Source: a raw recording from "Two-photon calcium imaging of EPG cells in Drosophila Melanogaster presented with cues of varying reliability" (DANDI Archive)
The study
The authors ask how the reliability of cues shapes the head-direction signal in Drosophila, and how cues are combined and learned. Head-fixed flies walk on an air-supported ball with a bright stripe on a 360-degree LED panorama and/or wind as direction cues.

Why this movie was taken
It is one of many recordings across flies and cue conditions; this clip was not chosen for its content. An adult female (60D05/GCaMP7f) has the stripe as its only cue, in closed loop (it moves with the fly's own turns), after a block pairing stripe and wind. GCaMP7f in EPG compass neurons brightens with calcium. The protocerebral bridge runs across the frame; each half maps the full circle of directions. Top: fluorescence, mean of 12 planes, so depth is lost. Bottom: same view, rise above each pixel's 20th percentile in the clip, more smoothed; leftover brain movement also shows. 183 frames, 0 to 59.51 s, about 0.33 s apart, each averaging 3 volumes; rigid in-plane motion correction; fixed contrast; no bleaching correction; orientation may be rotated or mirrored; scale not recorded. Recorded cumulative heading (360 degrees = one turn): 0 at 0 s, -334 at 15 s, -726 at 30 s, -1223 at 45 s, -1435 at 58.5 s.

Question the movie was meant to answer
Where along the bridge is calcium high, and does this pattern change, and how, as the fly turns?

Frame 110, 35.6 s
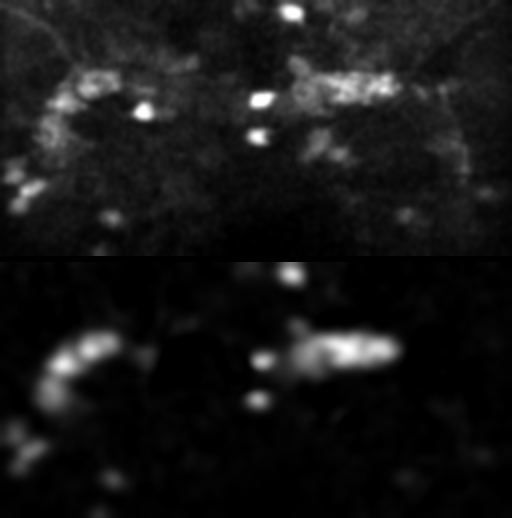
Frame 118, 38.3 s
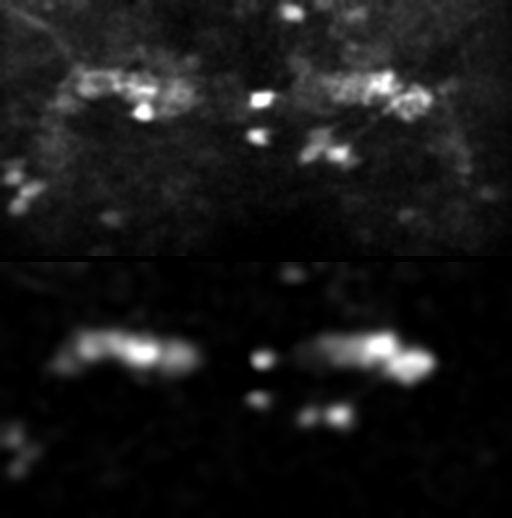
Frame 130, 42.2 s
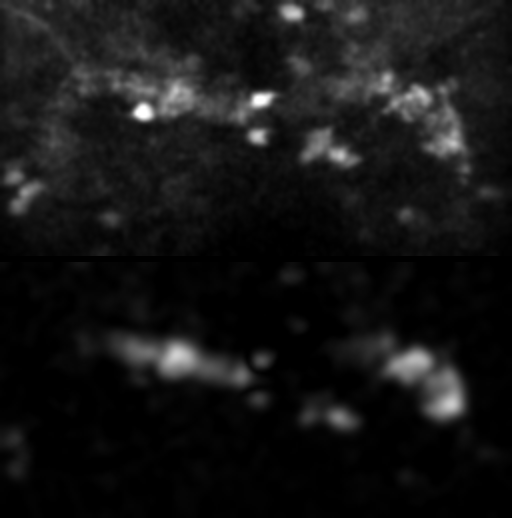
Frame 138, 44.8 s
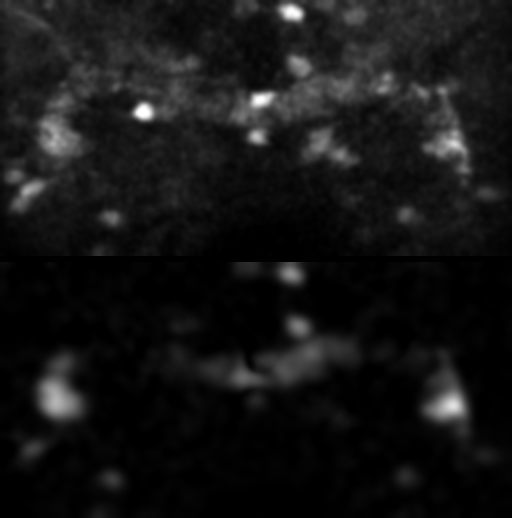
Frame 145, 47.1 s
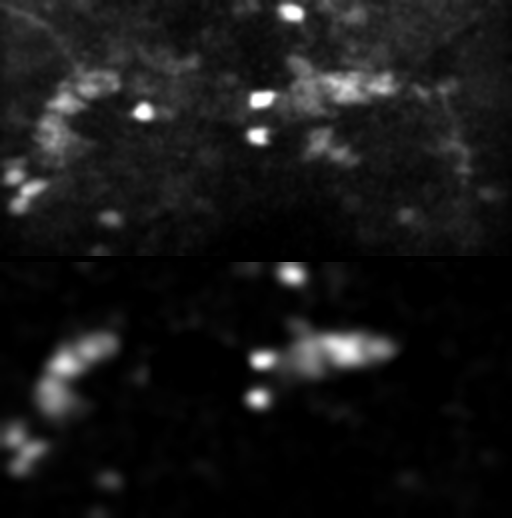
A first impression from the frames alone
The EPG bump slips back about two glomeruli during forward turning, then makes up the error in about 1 s. Seen: after 39.6 s both copies slide back through 40.9 s and trailing glomeruli re-light, while recorded heading only goes forward, at 25-55 degrees per second. At 44.1 s the pattern matches 15 s, although heading is over 120 degrees farther along in its turn. It then advances about 80-100 degrees by 45.1 s, much more than the fly turns. Inference: PEN integration alone would carry the error on, so the stripe probably recaptured the bump. The backward slip has no obvious cause in the background. It may be a leftover influence of the earlier wind pairing, a transient loss of PEN drive, or a fast unsampled counterturn.

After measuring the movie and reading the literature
Fly compass signal smears, then reforms lagging
Once in one minute-long movie, a fly's compass activity spread over most of its map for about 1.5 seconds and then re-formed behind the fly's recorded heading, but the images cannot tell a true lapse of the compass from very fast movement blurred by slow imaging.

The test that would settle the cause, full-rate ball yaw and stripe position over 38-46 s, could not be run. This is one event in one fly.

As the fly circles four times, paired bands of EPG calcium travel along the bridge with it. At 39.6-40.9 s the centre of mass moves back 86 degrees in both halves, the largest of 19 backward excursions (next 48). Trailing glomeruli gain calcium while leading ones dim, the frame does not move, and every sampled heading advances. That much of the reader's observation holds.

But no compact bump slides back. Vector length falls to 0.23, the lowest of 183 frames, and peak activity halves. Activity covers most of the map for about 1.5 s, condenses at 42.2 s some 60 degrees behind, flattens again at 42.8 s, stays 60-90 degrees behind until 44.5 s and then catches up. Recovery took about four seconds, not one. At true heading samples the lag is about -67 degrees where others reach -52 and +66, and one other interval has a larger mismatch; only with a 0.3 s lag does the event stand out in position.

Could averaging have made it? Yes. One smooth counterturn, averaged over 0.33 s and filtered as calcium, keeps a recognisable bump. But 7 of 60 simulated rapid swings, all of +-120 degrees at 1.5 Hz or faster, flatten it as deeply. The event frames are well described as sums of ordinary bump positions with normal total weight and normal residual, as blur predicts, though this flexible fit would also accept a truly broad bump. The low single-bump R2 partly reflects low contrast, since its absolute residual is ordinary. Against blur, no such swings are recorded, they must cancel at two heading samples, and left-right agreement dips to 0.66 at 41.2 s, unexplained. The 12-plane mean also hides depth.

It is absent from 0 of 183 frames-with-failure in the same fly's wind block, that is, no frame there falls below the R2 of 0.85 that 4 main-movie frames fall below, and from two other wind movies; the two other stripe movies cannot be tested. It occurs on 1 of 4 passes through the same headings, which speaks against a fixed hidden stripe sector.

I put blur of fast movement at 45% and a transient loss of localisation at 35%. Wind memory, PEN loss and stripe recapture are untested. The source paper discards poorly fitted time points and, in the passages read, does not describe such events. Nearest in print are drift and weakened bumps in PMC5440168.

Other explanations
1. Transient loss of localisation in the network (broad bump for ~1.5 s, re-forming behind heading). For: spread lasts 4-5 frames, heading samples show no reversal, 0 of 183 such frames in the same fly's wind block. Against: conserved total and normal mixture residual do not require it; n = 1. ~35%.
2. Two abrupt jumps of the bump. For: simulated jump and return gives R2 0.18-0.63. Against: sharp frames expected between jumps, none at 40.2-41.5 s. ~8%.
3. One smooth counterturn of 86-130 deg, or a clean slide. Simulations keep length >=0.37 and R2 >=0.93; 40.5 s heading is forward. ~4%.
4. Stripe hidden or display fault. A panel is missing and the back of the panorama taped, but 3 other passes through those headings lack the event; a one-off fault is untestable. ~5%.
5. Motion or focus artefact: in-plane excluded; depth not resolvable in a 12-plane mean, but control spot steady. ~3%.
Leftover wind pairing, PEN loss and stripe recapture are mechanisms with no test here.

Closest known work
PMC5440168 (opened, passages) is nearest for the phenomenon: EPG bump drifts from heading, and PEN block gives a weaker, more variable bump; turns with low vector amplitude excluded. Left as new: a single spontaneous second-scale spread with a stripe present, cause unknown.
PMC12321575 (opened, passages): same data; wider bumps go with less informative cues and poorer encoding. Differs: block and individual averages.
PMC10060160 (opened, passages): mouse head-direction gain covaries with cue-driven reset speed. Differs: species, imposed cue shift.
PMC9584540 and PMC13450861 (abstract only): ring-attractor models with several bumps, and with uncertainty; neither tests this.
Two title searches for the main fly papers did not return them, so absence from print is not established.

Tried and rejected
- In-plane motion, repeated frames: none. The first difference metric was invalid (unsigned overflow), redone in a check.
- Clean slide and single smooth counterturn: simulated shape does not match.
- 360 deg fast turn: matches shape with slow decay, but cumulative heading has no such turn.
- Fixed bad stripe azimuth: other passes lack it.
- My own first preference, network collapse: lowered after a check, because mixture residual and weight sum are normal and 7 of 60 oscillation settings match.
- Vector length in 15981925 and 15981971: discarded.
- Two separate bumps: mixture not unique, not claimed.

